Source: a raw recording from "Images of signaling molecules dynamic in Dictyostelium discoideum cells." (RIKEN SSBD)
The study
The authors film starved Dictyostelium amoebae by confocal microscopy and compare where and when two chemotaxis signals, soluble guanylyl cyclase (sGC, which makes cGMP) and the lipid PIP3, appear at the cell membrane. Cells migrate spontaneously or receive the chemoattractant cAMP as a gradient, a uniform step or brief pulses.

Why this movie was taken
It is one of several recordings of gc-null cells (both guanylyl cyclase genes deleted, AX3 background, starved 5-7 h) expressing GFP-tagged full-length sGC (grey, the only channel). Cells are on glass in a flow chamber with 4 mM caffeine, which blocks their own cAMP production, and 5 nM caged cAMP. The log records one 1.5 s, 405 nm flash upstream, from 30.0 to 31.5 s (at frame 11, counting from 1); released cAMP flows past within a few seconds. The cAMP is not visible and the flow direction is unknown. The archive label "spontaneous" is inferred to refer to the frames before the flash. Single plane, 31 frames about 3 s apart, 0 to about 90 s; 0.127 µm per pixel after 2x enlargement. Lightly smoothed, fixed contrast, no bleach or drift correction.

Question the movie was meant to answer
How is sGC-GFP distributed in the cells before and after the flash, and does its distribution change, when and where?

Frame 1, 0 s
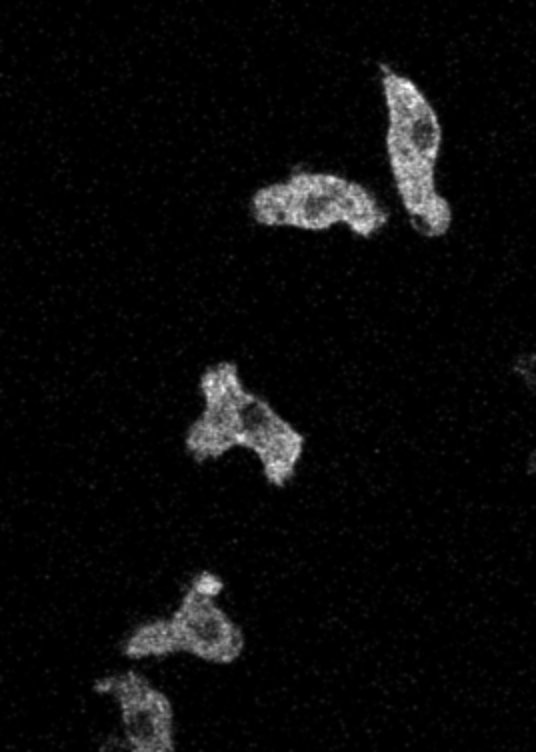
These are starved Dictyostelium amoebae, developed enough to crawl toward cAMP. From other work, cAMP binds the receptor cAR1, and G-protein and Ras signalling then activate guanylyl cyclase. The cGMP it makes acts through GbpC to promote myosin II filaments in the cortex, which helps suppress side protrusions and retract the rear. The sGC protein also has a structural role: part of the pool binds the actin-rich cortex, particularly at the leading edge. Because both native cyclases are deleted, the tagged sGC should be the cell's only source of cGMP. Caffeine silences the cells' own cAMP relay, so the coming flash should act as a brief pulse from outside, testing whether sGC moves from cytosol to cortex.

Before that pulse, most sGC-GFP sits in the cytosol. It fills the cell bodies with a grainy signal and is depleted from a round area in several cells, probably the nucleus, and from smaller vacuole-like spaces. No cell has a continuous bright rim. One lower cell has a brighter knob at the end of a projection, and the branched central cell is brighter at an inner bend and along part of one end. These may be local cortical enrichment in spontaneous protrusions, but thicker cytoplasm in the optical section could look similar. Cell shapes range from elongated to branched, as expected without a directional cue, though one frame cannot show which ends are advancing.

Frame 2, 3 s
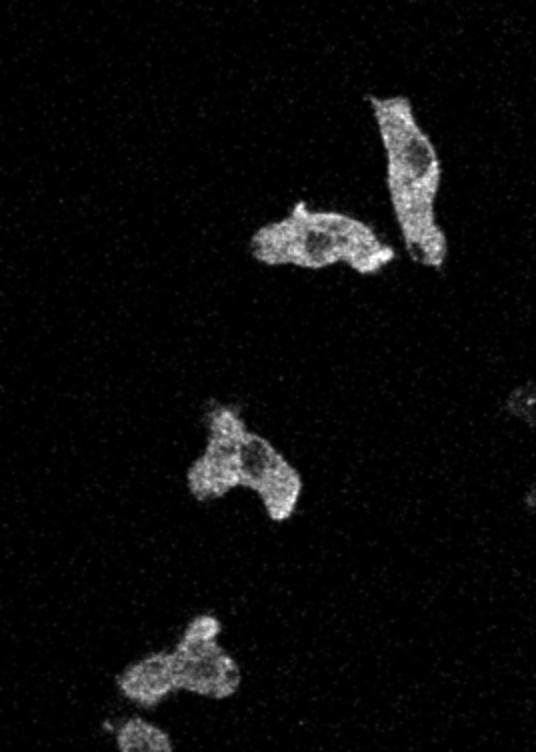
Before any added cAMP, some cells concentrate sGC-GFP in small cortical patches, probably where spontaneous actin assembly gives the N-terminal region of sGC something to bind. The clearest case is the horizontal upper cell: within 3 s a bright cap forms across its end nearest the neighbouring cell, and a bright nub stands out on its upper flank, where there was only a faint bump. A thinner enriched line runs along part of that flank. The rest of the cytoplasm keeps its grainy signal, so only a small fraction of the pool has moved.

Other patches hold or shift. The lower cell's knob keeps about twice the signal of its cell body, while the spot at the central cell's inner bend weakens slightly and one lower end of that cell brightens. All cells moved together by roughly 5 µm, so this is a shift of the field, not migration; a small focus change with it could alter some of these contrasts.

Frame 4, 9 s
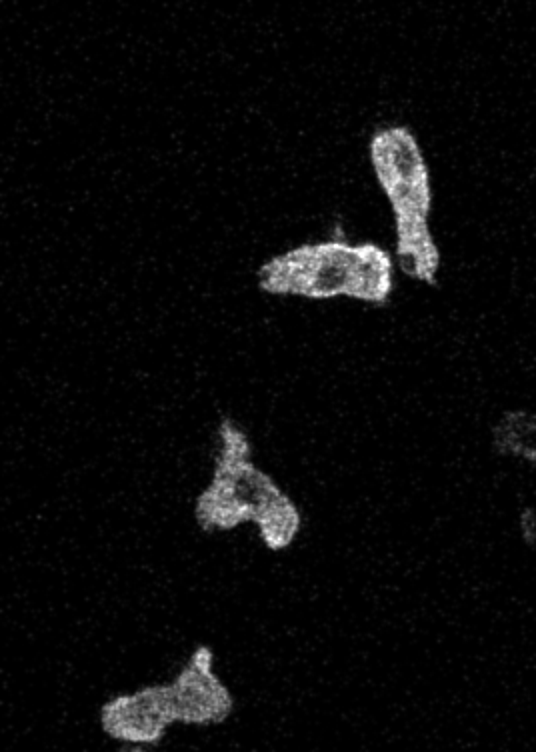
The horizontal upper cell keeps rebuilding sGC at the same end without added cAMP, which suggests a persistent front whose cortical binding sites turn over within seconds. The cap seen at 3 s had largely dispersed by 6 s. By 9 s a new enriched band lines the whole blunt end facing its neighbour and continues as a thinner line along the upper flank. Meanwhile the flank nub lost its bright sGC, leaving only a faint wisp there. Probably actin in the small projection disassembled while a broader actin-rich front formed, with cytosolic sGC exchanging onto it. The cytosol stays bright, so most of the pool remains unbound.

The other cells form no comparable broad rim, but the lower cell holds sGC at the knob of its narrowing projection, still nearly twice the body signal, so a patch can outlast the horizontal cell's cap. The central cell's upper arm also narrows. A dark round compartment near the vertical cell's lower end looks larger, perhaps a filling contractile vacuole. The whole field shifted again between 6 and 9 s, so some of these differences could reflect focus.

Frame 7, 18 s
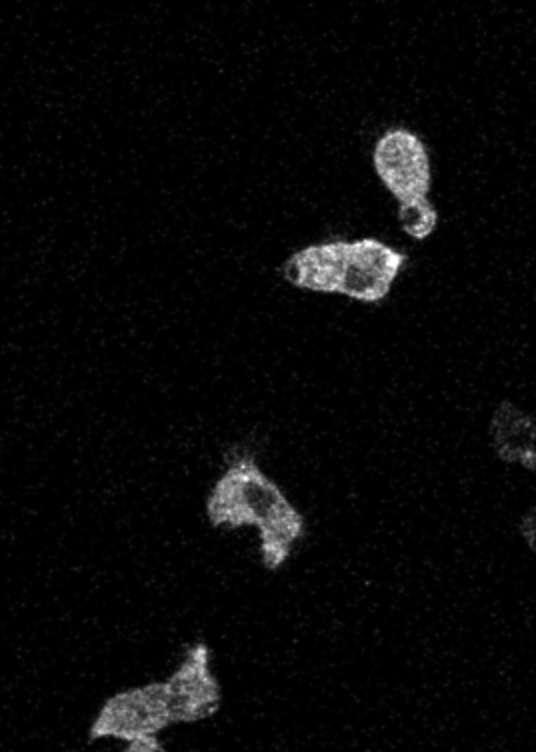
The horizontal upper cell is migrating spontaneously, with sGC-GFP marking its front before any added cAMP. The enriched band lines its blunt end through 15 s, then by 18 s narrows to a pointed corner while the lower part of that edge dims. That end advances about 2 µm and the tapered opposite end follows by about 3 µm, supporting the earlier front assignment. Probably actin assembly is now confined to the corner, and cytosolic sGC binds there. This band outlasts the 3 s cap, so enrichment can persist for several seconds.

Other cells mainly retract. The vertical cell draws in its lower end by about 5.5 µm, slowing by 18 s, and becomes pear-shaped with a narrow neck while its upper end stays put. Myosin II contraction is the likely cause, though it is not imaged. The dark compartment remains in the shrinking bulb, with no sign of discharge. The central cell's upper arm fades and shortens as a lower arm extends, but neither cell forms a comparable leading-edge band. The lower cell still keeps sGC at the tip of its upper projection, where it has lasted since the start.

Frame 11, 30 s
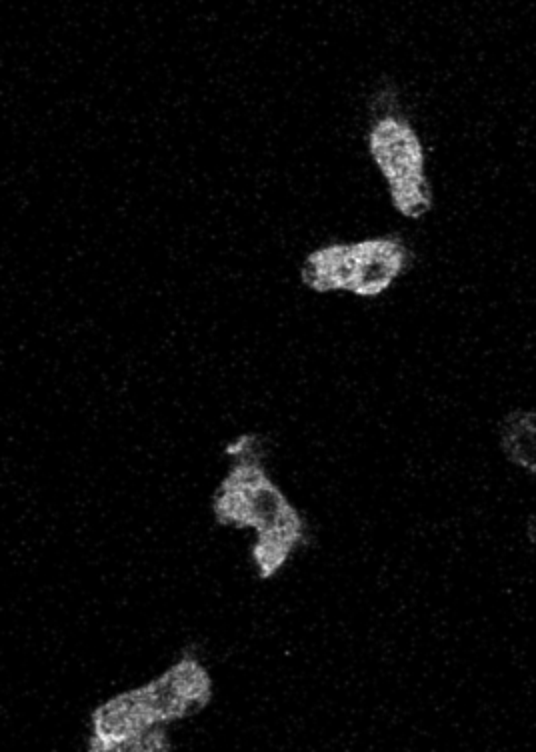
The cells end the baseline still making and losing local sGC patches. The flash only begins at 30 s, so cAMP has probably not yet reached them. The horizontal cell's bright front corner dims by 21 s and rounds off by 27 s. This front barely advances while the rear follows by about 2 µm, so the cell shortens. Probably actin assembly there has waned, removing sGC binding sites while rear contraction continues.

New patches arise elsewhere: a bright spot marks the central cell's lower tip at 27 s, then sGC caps its re-extended upper arm at 30 s. The lower cell abruptly loses the sGC at its upper projection between 18 and 21 s and gains a band at its opposite end, along the edge it shares with a neighbour.

The vertical cell absorbs its rear bulb. Its large dark compartment is gone by 24 s, consistent with contractile vacuole discharge or movement out of plane, but smaller dark spaces show at the same end by 27-30 s, perhaps the vacuole refilling. A faint extension ahead of its upper end is probably a thin or out-of-focus pseudopod, without a bright cap. No cell has a continuous sGC rim.

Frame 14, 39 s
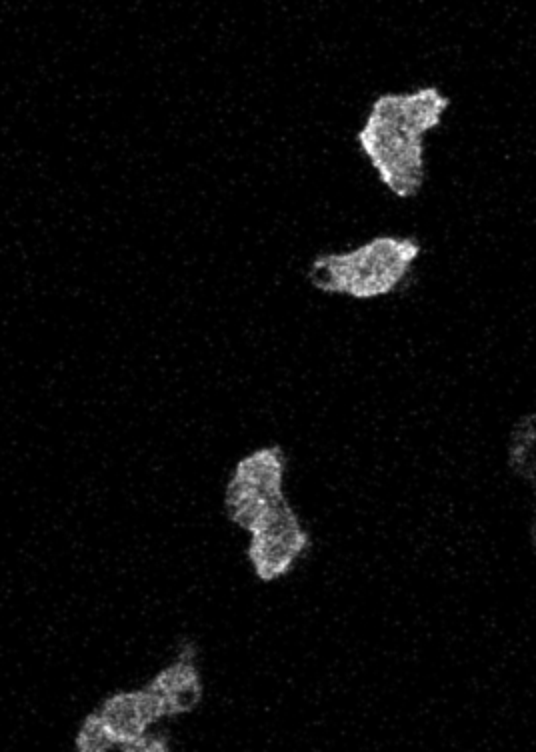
The cells now move sGC from cytosol to cortex over longer stretches than in the baseline, probably a first response to the passing cAMP. At 33 s there is little new enrichment. By 36 s the vertical cell lines one flank with sGC-GFP and swells a bright side lobe near its upper end. By 39 s the flank band is brighter and reaches the lower tip, while that tip has drawn in by about 2.5 µm; nearly a fifth of its rim is strongly enriched, against at most 2% before the flash. The central cell outlines its lower end at 36 s, about doubling its largest earlier extent. The horizontal cell regrows a projection at its old front that becomes a bright knob by 39 s, no more than its spontaneous front carried.

In other work, cAMP triggers cortical actin assembly within seconds (PMC3795335), so new actin may supply the binding sites. The near-synchrony supports a shared trigger, and companion cells given flashes of 0.5-2 s also peak at 36-39 s, some with nearly complete rims. Here recruitment is patchy, and the lower cell only keeps the band it already had against its neighbour. The horizontal cell's presumed nucleus leaves the plane by 36 s, so focus may contribute.

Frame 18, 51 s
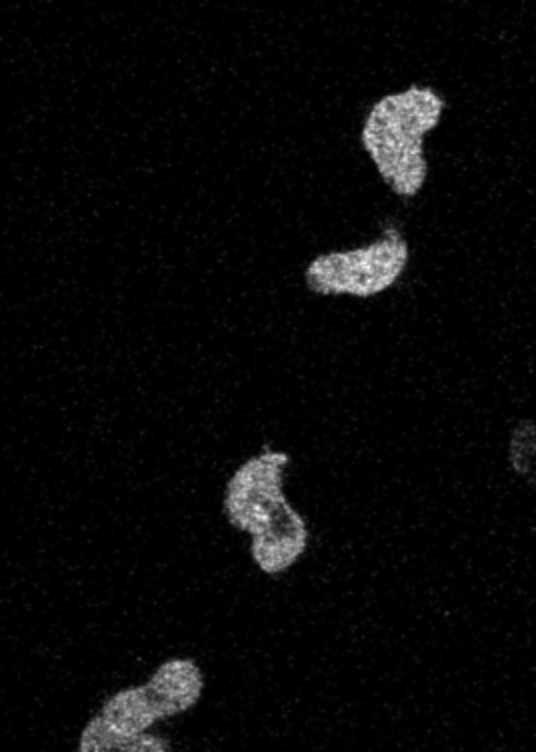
The cells release sGC from the cortex back into the cytosol, so the recruitment after the flash was transient. The vertical cell's flank band shrinks to its apex by 42 s and is nearly gone by 45 s. A small spot remains at 48 s, and by 51 s the signal is almost even to the edge. The horizontal cell's bright knob narrows to a tip at 42 s, then fades and draws back, and the lower cell's band against its neighbour weakens over the same seconds. This shared loss supports a brief cAMP response, probably because the first actin burst is disassembling and removing binding sites.

The cells also become smoother: the vertical cell loses its angular corners, and the lower cell withdraws its upper projection by 45 s. This resembles the known "cringe", in which cGMP-driven myosin contraction may contribute. The response is not uniform, as the central cell's upper edge briefly brightens at 48 s and the horizontal cell starts a faint projection toward its neighbour. Its rear dark compartment, probably a contractile vacuole, is gone by 51 s, through discharge or a focus change.

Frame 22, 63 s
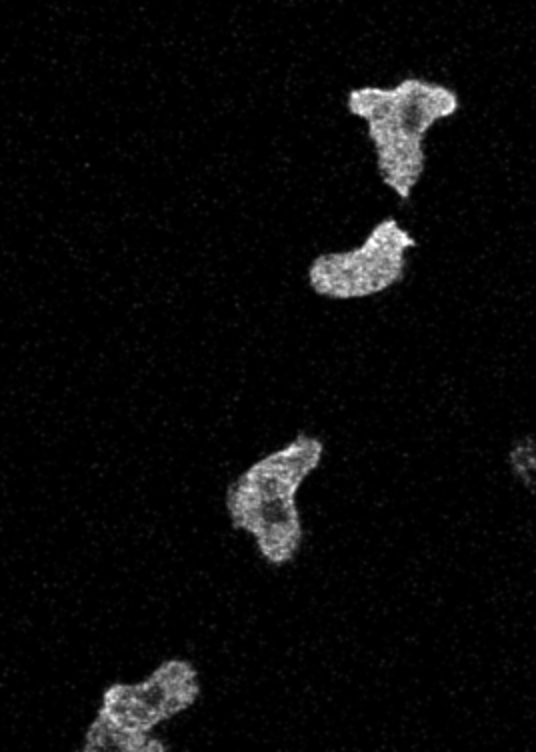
The cells have left the smooth, mostly cytosolic state and are making new pseudopods, with sGC returning to the cortex mainly where they protrude. The vertical cell lines its upper corner with sGC-GFP by 57 s, and that corner extends about 1.5 µm by 60 s. A second arm then pushes out on the opposite side by 63 s. Both arms and the edge between them carry a bright rim, while the lower end tapers to a point without advancing, as expected of a rear.

The horizontal cell fills its faint projection into a bright knob by 57 s, concentrates sGC on one side at 60 s, then forms a spiky corner. The central cell extends its upper arm by about 5 µm with weaker edge enrichment, and the lower cell outlines a new corner from 60 s.

All four cells regain sGC patches at 60-63 s, about 30 s after the flash. Starved cells elsewhere show a second, slower actin phase about 20-25 s after cAMP, linked to pseudopod extension (PMC3795335), which may supply these binding sites. In two companion flash recordings cortical sGC also recovers at about 57-63 s, so a stimulus-timed phase is favoured, although similar fronts formed before the flash and resumed spontaneous protrusion remains possible.

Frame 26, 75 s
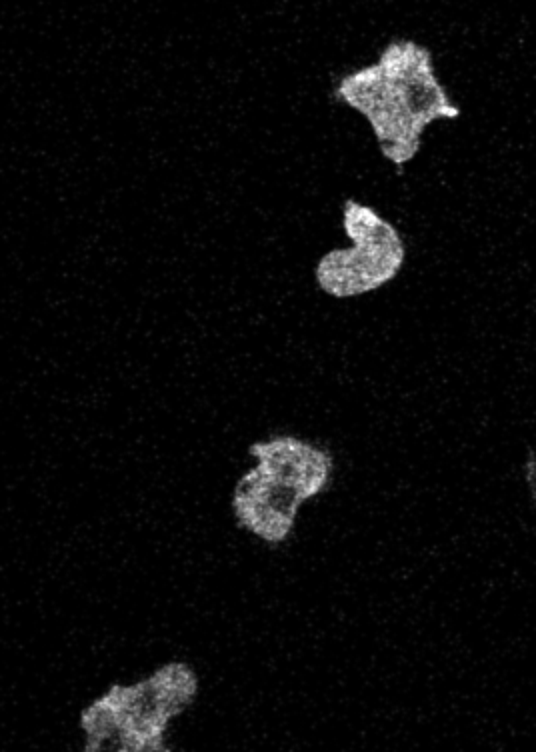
The cells keep their sGC in short-lived patches that now follow a changing set of pseudopods. The horizontal cell shows this best. Its spiky corner smooths by 66 s as sGC-GFP gathers on the inner flank beside it, and by 69 s a bright, ruffled pseudopod has pushed out there. The pseudopod turns the front and bends the cell into a C, while the rear barely moves. Recruitment before clear protrusion fits actin assembling first and supplying binding sites.

The vertical cell advances a central lobe by about 6 µm between its two arms, and its rear follows by about 3.5 µm, briefly trailing a thin strand, probably a retraction fibre. The cell therefore spreads as it moves. The brightest sGC stays on the side arms, ending as a small knob on one, so enrichment does not simply scale with advance. A dark rear compartment at 72 s, possibly a contractile vacuole, is smaller by 75 s.

The central cell draws in and rounds by 72 s, then broadens its upper end without a strong rim. This lack of synchrony favours resumed spontaneous motility over one shared cAMP phase.

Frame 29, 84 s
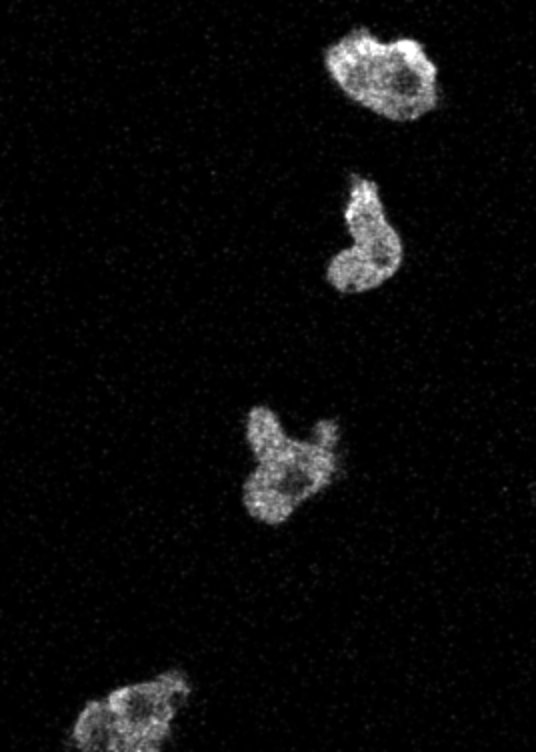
The cells concentrate sGC in fronts that are being remodelled, and these fronts stay out of step between cells. The C-shaped cell caps its new pseudopod with sGC-GFP at 78 s. The tip then pushes forward, about 3 µm in total, and by 84 s its frayed end is dimmer while the signal lies behind it and on one flank. Probably older actin behind the tip keeps sGC bound while fresh protrusion outruns it.

The vertical cell loses its bright side knob by 78 s, then lines two front lobes and the notch between them with sGC, as if the front were splitting. Its rear draws in by about 6 µm and the cell becomes compact. The dark rear compartment is larger again at 78 s and faint by 84 s, so its earlier shrinkage was not a final discharge; refilling or focus could explain this.

The central cell extends two arms, one by about 5 µm, without bright caps, so strong sGC enrichment need not accompany protrusion. The lower cell gains a band at one shoulder, beside its neighbour, as its projection narrows; overlapping cell edges could add to that brightness.

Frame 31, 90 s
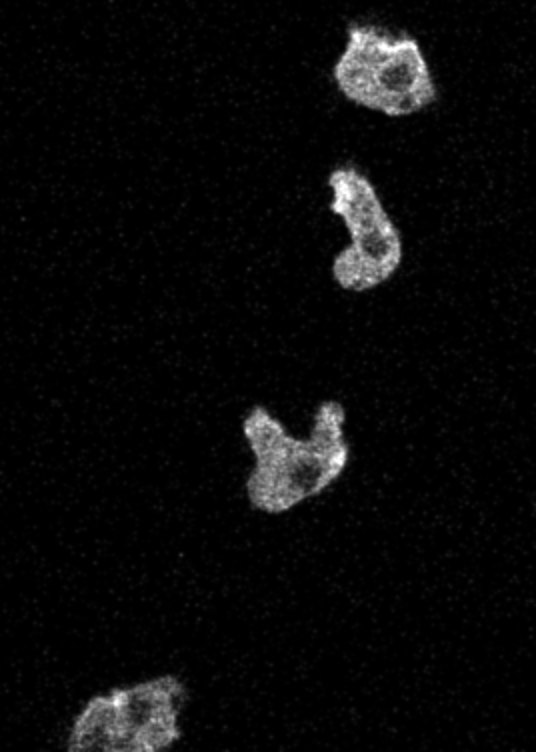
The cells end the recording as they began it, with most sGC in the cytosol and small cortical patches that move as protrusions change. The C-shaped cell concentrates sGC-GFP along the inner flank of its pseudopod at 87 s, then resolves this into two bumps by 90 s as its tip advances about 1 µm and tilts toward that side. Actin assembly there is probably steering the front.

The vertical cell keeps sGC along its front edge while a dim fringe appears beyond it by 90 s, again suggesting that fresh protrusion outruns the sGC-binding cortex. The central cell lengthens one arm by about 2.5 µm without a cap, yet gains a bright patch on the flank at its base. The lower cell's shoulder band shrinks to a spot.

Across the movie, the clearest shared change is the brief, patchy recruitment at 36-39 s, largely lost by 51 s, followed by renewed patches in all four cells at 60-63 s. Companion flash recordings peak at the same 36-39 s, which strengthens the link to cAMP, but with few cells and no unstimulated control it remains probable. Since cGMP is not imaged, sGC location does not show its activity.

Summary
Starved Dictyostelium cells keep most sGC in the cytosol and bind a small fraction at the cortex, probably where actin assembles. In other work, cAMP activates sGC, and its cGMP promotes myosin II filaments that support rear retraction.

Before the flash, the cells already made and lost sGC patches. The horizontal cell capped its front at 3 s, rebuilt the band at 9 s, moved forward to 18 s and lost the bright corner as the front stalled by 27 s; the lower cell held a bright projection tip from 0 to 18 s. After the flash at 30-31.5 s, three cells gained cortical sGC at 36-39 s, most strongly along the vertical cell's flank. Most of this was gone by 51 s, when the cells were smoother. All four cells regained patches by 60-63 s, mainly on new pseudopods, which then fell out of step. The horizontal cell turned through a new sGC-rich pseudopod at 66-69 s, and by 90 s patches still marked changing fronts and flanks.

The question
Partly answered. Before the flash, sGC-GFP is mainly cytosolic, with patches at protrusions and flanks that last from about 3 s to 18 s or more. About 5-8 s after the flash, cortical enrichment lengthens beyond its baseline range in the vertical and central cells and forms a knob on the horizontal cell (36-39 s). It never becomes a continuous rim, and the lower cell only keeps a band it already had. sGC largely returns to the cytosol by 51 s, then reappears locally from 57 s. Three companion flash recordings also peak at 36-39 s, and after the 1.5 and 2 s flashes some cells form nearly complete rims. The shared timing makes a cAMP response probable, and weaker here than in the companion with the same 1.5 s flash. The cells' spontaneous patches, the unseen cAMP dose, possible focus changes and the lack of an unstimulated control stop short of proof.

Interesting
1. The cells can protrude beyond their sGC-rich cortex. The C-shaped cell's tip dims at 84 s with signal behind it, and the central cell extends arms without caps. sGC may bind older or particular actin networks. I am moderately sure of the pattern, less of the cause. Co-imaging with LimE and total cytosol would test it.

2. sGC gathers on the horizontal cell's inner flank at 66 s, before a pseudopod turns the cell at 69 s. The patch may mark, or help choose, the new front. Confidence is low to moderate, from one cell. Faster imaging, latrunculin and catalytically dead or cortex-nonbinding sGC would separate these.

3. After the flash, the vertical, horizontal and central cells come to extend fronts toward the same side by 90 s. This could be directional memory of the passing pulse or a response to flow. Confidence is low, because two had begun extending that way by 30 s. Reversed flow and mock flashes, with many tracked cells, would test it.

